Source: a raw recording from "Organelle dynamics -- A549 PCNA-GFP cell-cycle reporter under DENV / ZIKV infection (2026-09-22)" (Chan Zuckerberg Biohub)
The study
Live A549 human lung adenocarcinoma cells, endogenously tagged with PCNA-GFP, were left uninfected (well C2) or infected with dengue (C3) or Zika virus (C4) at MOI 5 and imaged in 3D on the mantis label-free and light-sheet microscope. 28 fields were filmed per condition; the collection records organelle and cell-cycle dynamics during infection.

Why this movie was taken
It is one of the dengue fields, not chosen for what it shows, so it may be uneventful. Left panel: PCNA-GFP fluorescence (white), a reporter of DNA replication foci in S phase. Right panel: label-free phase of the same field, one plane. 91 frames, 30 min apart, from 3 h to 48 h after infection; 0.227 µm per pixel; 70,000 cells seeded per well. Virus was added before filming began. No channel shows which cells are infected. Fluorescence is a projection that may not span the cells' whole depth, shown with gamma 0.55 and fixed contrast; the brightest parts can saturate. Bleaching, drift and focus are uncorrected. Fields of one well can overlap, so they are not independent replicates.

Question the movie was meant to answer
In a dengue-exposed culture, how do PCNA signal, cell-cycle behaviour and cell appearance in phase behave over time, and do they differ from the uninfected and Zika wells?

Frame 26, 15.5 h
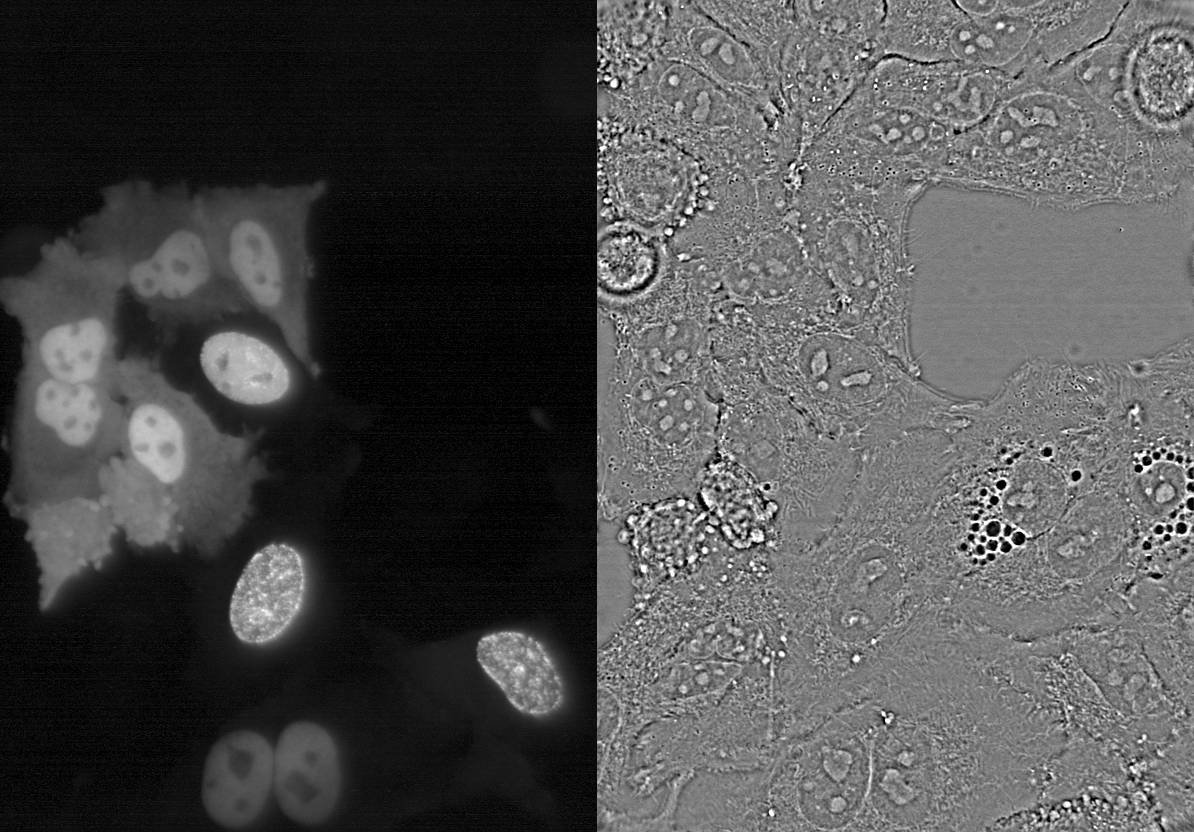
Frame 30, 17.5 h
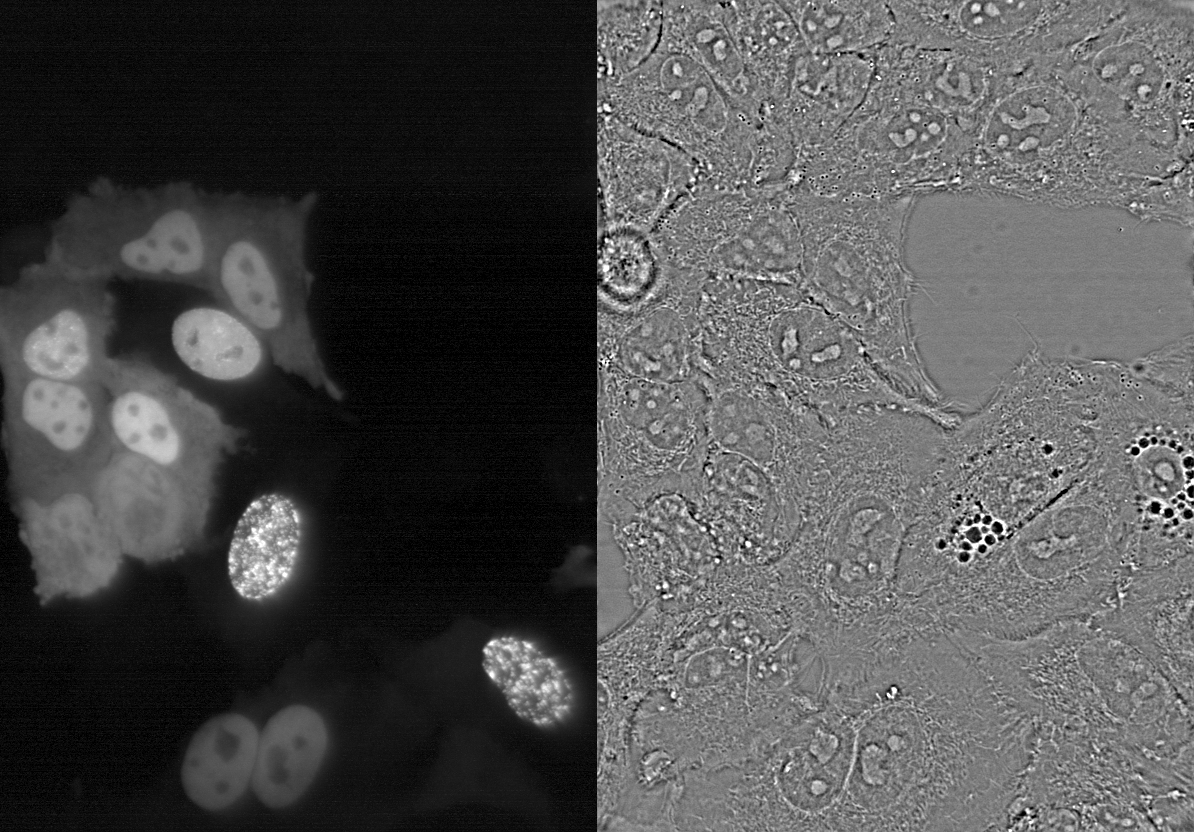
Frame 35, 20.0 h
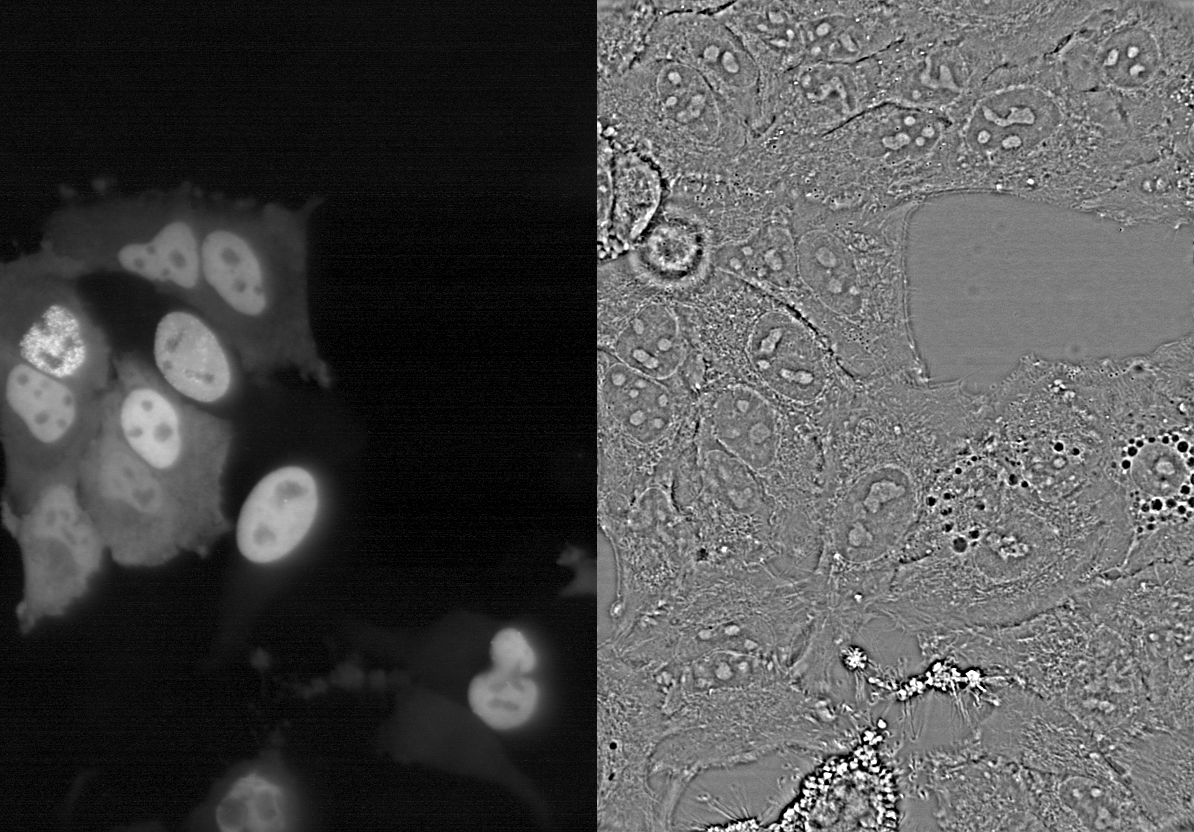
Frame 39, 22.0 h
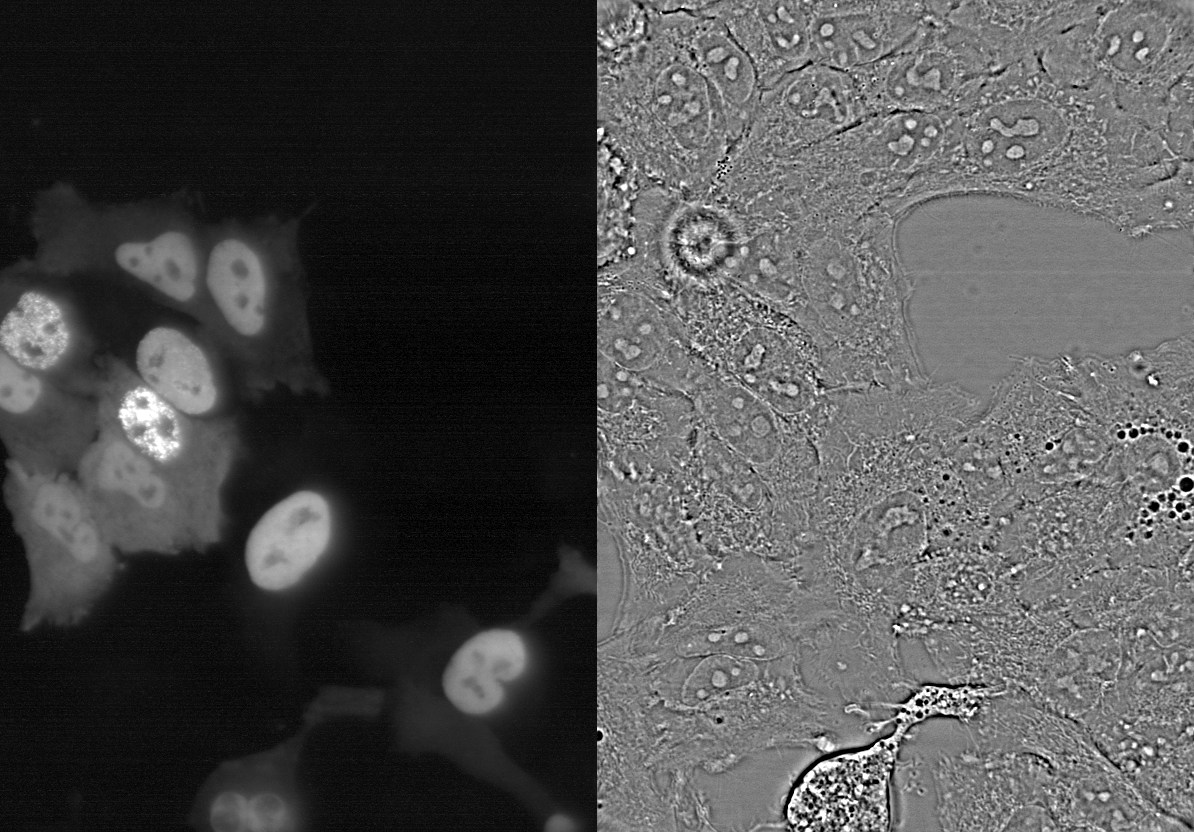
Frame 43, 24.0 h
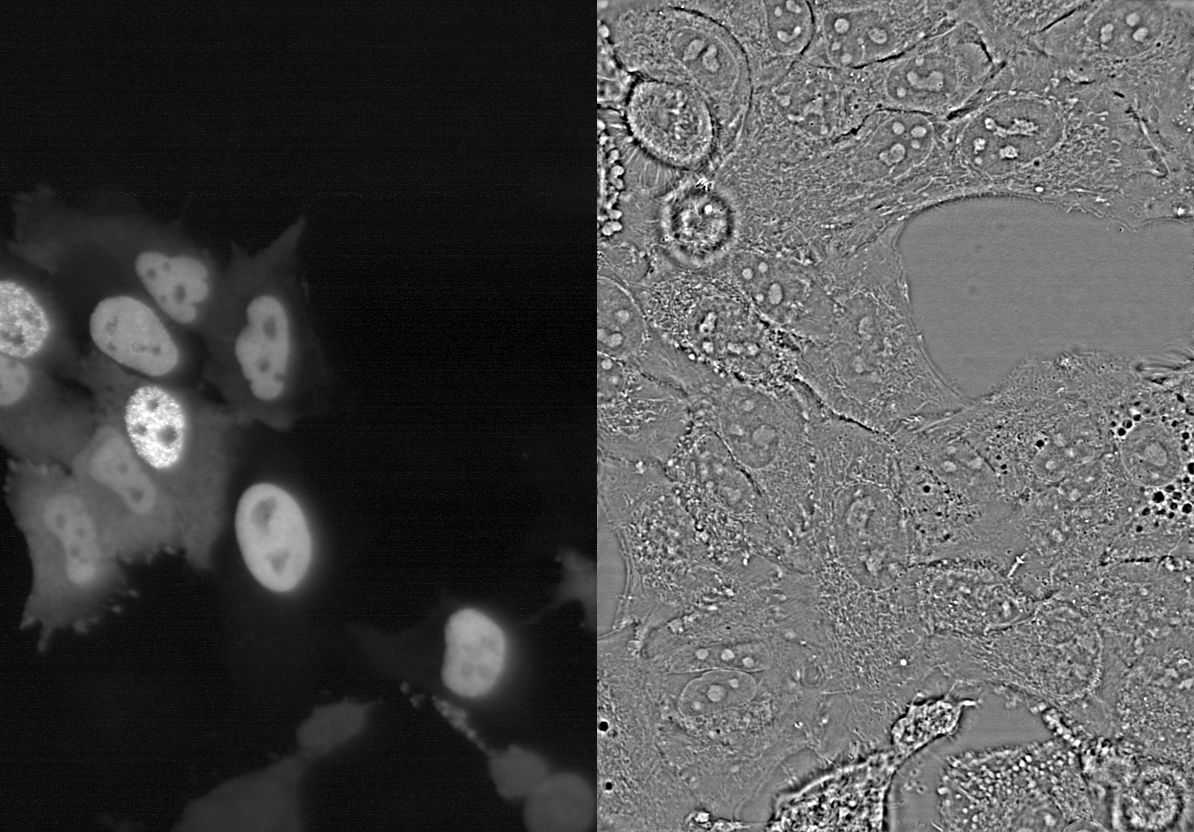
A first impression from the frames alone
Replication foci vanish from a mid-S-like nucleus within 30 min, and the cell then sits undivided for over 32 h. Seen: dense fine and rim foci at 14.5-15 h give way by 15.5 h to almost even PCNA with weak specks. The few large bright foci that preceded replication's end in the corner and central nuclei are absent. The nucleus regains no clear foci and does not divide or die by 48 h, while most labelled neighbours collapse. Established: PCNA normally enlarges into coarse late-S foci before unloading. Inference: clamps may have unloaded with replication unfinished (checkpoint, nucleotide shortage or viral effect), leaving a stable arrest with partly replicated DNA.

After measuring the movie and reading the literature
A dengue-exposed nucleus drops its replication foci early
In a dengue-exposed culture, one cell copying its DNA lost nearly all its visible replication sites within about half an hour, before the usual final stage, and then stayed whole and undivided for over 32 hours; whether its DNA was left half copied, and whether dengue was the cause, was not tested.

First, what could not be tested: no EdU, DNA content, damage or infection marker exists here, and no raw z-stack was available. Unfinished replication, arrest and a viral cause are therefore inference. The dengue excess that could be tested was not significant.

In a normal S phase these nuclei pass from fine foci, to fine foci with a bright rim, to a few coarse spots, and then clear. I saw the coarse stage in 19 of 19 comparison exits: seven dengue-exposed, nine uninfected, three Zika-exposed. An endogenous PCNA reporter study describes the same maximum at the end of S.

One nucleus breaks the rule. It entered S near 4.5-5 h. Its contrast dipped to 0.150 at 15.0 h and fell to 0.069 at 15.5 h; bright foci went from 19 to 2. Total nuclear PCNA changed by about 5% and the nucleoplasm brightened, so the protein spread out. Foci did not return, and the nucleus was whole and undivided at 48 h.

Could the projection have made this? Two of two neighbouring S-phase nuclei kept contrast in the same frames, and nucleoli stayed clear, so focus or display is unlikely. Late foci outside the projected depth, or a very short late stage between 30-min frames, remain possible.

A second nucleus, in another dengue field, lost part of its contrast between 17.5 and 18.0 h (0.148 to 0.106), faded over hours and stayed undivided. Early abrupt exits were thus 2 of 9 in dengue, only one near-complete, and 0 of 9 in uninfected fields (p=0.47).

Several results cut the other way. Seven of nine dengue-exposed exits were normal, three of them at 18.5-20 h, including the probable sister. One uninfected nucleus faded slowly without coarse foci and stayed undivided, and a Zika nucleus faded before dying. Three saturated normal nuclei had peak contrast as low as this one, so the distinction rests on pattern, not the number.

The best reading is that DNA synthesis stopped early in this nucleus and PCNA was released. The nearest known result is hydroxyurea, which dissolves PCNA foci with a half-time of about two minutes and leaves residues, but those cells resume. Exit with unfinished replication is known after CDK4/6 inhibition. What is left as new is a single clear instance, without a drug and without return. Dengue-induced stress after 12 h in A549 makes infection plausible, but spontaneous damage fits as well. Counting such exits in all 84 fields, blind to condition, would decide whether dengue matters.

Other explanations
1. Spontaneous replication stress or light damage in a PCNA-GFP cell, unrelated to dengue: about 40% as the cause. For: 1 uninfected nucleus faded without coarse foci; most dengue exits (7 of 9) were normal. Against: 0 of 9 uninfected exits were abrupt and early, a small sample. 
2. Normal completion with a late stage too short for 30-min sampling: about 20%. For: A's contrast was already falling at 15.0 h, and its 10.5-11 h S phase is not far below 13-14 h. Against: 19 of 19 comparison exits show the coarse stage. 
3. S completed, then long G2 arrest: follows if rival 2 holds. 
4. Late foci outside the projected depth: about 5%. Against: fine foci were visible one frame earlier, and nucleolar outlines stayed clear. Needs z-stacks. 
5. Focus, saturation or display artefact: under 2% (2 of 2 same-frame neighbours unaffected). 
6. Forks stalled with too little PCNA to see: possible. About 18% of PCNA remained per fork after hydroxyurea, so lost foci do not prove full unloading.

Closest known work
Nearest: PMC11765805 (opened). Hydroxyurea dissolves PCNA foci within minutes into the nucleoplasmic pool. Same: abrupt redistribution with weak residues. Differs: drug, no virus, foci return on washout and cells cycle on. Left as new: an unprovoked or infection-associated instance, without return, in one nucleus. 
PMC3447815 (opened): low-dose hydroxyurea removes mid- and late-S PCNA patterns; those cells finish S and divide after a prolonged S. 
PMC8922273 (opened): after prolonged CDK4/6 inhibition, cells fail to complete replication and exit the cycle depending on p53; resembles the inferred outcome. 
PMC5464964 (opened): endogenous PCNA reporter; foci grow to a maximum at the end of S, and PCNA loss marks exit. The norm that A breaks. 
PMC10653888 (opened): PKR stress after 12 h and translation arrest by dengue 4 in A549; no replication readout in the passages read. 
PMC9093132 (opened at passages): Zika, DNA damage and unscheduled mitosis; different outcome. 
PMC9937006 (abstract only): a coronavirus arrests S phase through DNA polymerase delta subunits; population level.

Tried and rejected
Focus or frame artefact, saturation and swapped identity: rejected. Hidden late stage: disfavoured, not excluded. Dengue enrichment: tested, not significant. Contrast alone as a classifier: fails for three saturated nuclei, so the missing coarse stage rests on the images. 
Not counted as evidence: dying or edge fragments hit by the detector. Two Zika nuclei (C_4_0073 #1, sparse foci on a raised background when its track ended; #11, slow fade then death) are unresolved and speak against calling atypical fading dengue-specific. 
Limits: two further uninfected exits (C_2_0028 #4, C_2_0188 #6) were detected or plotted but not imaged; tracks break during fast movement; several nuclei are related by descent, so the Fisher tests overstate independence.

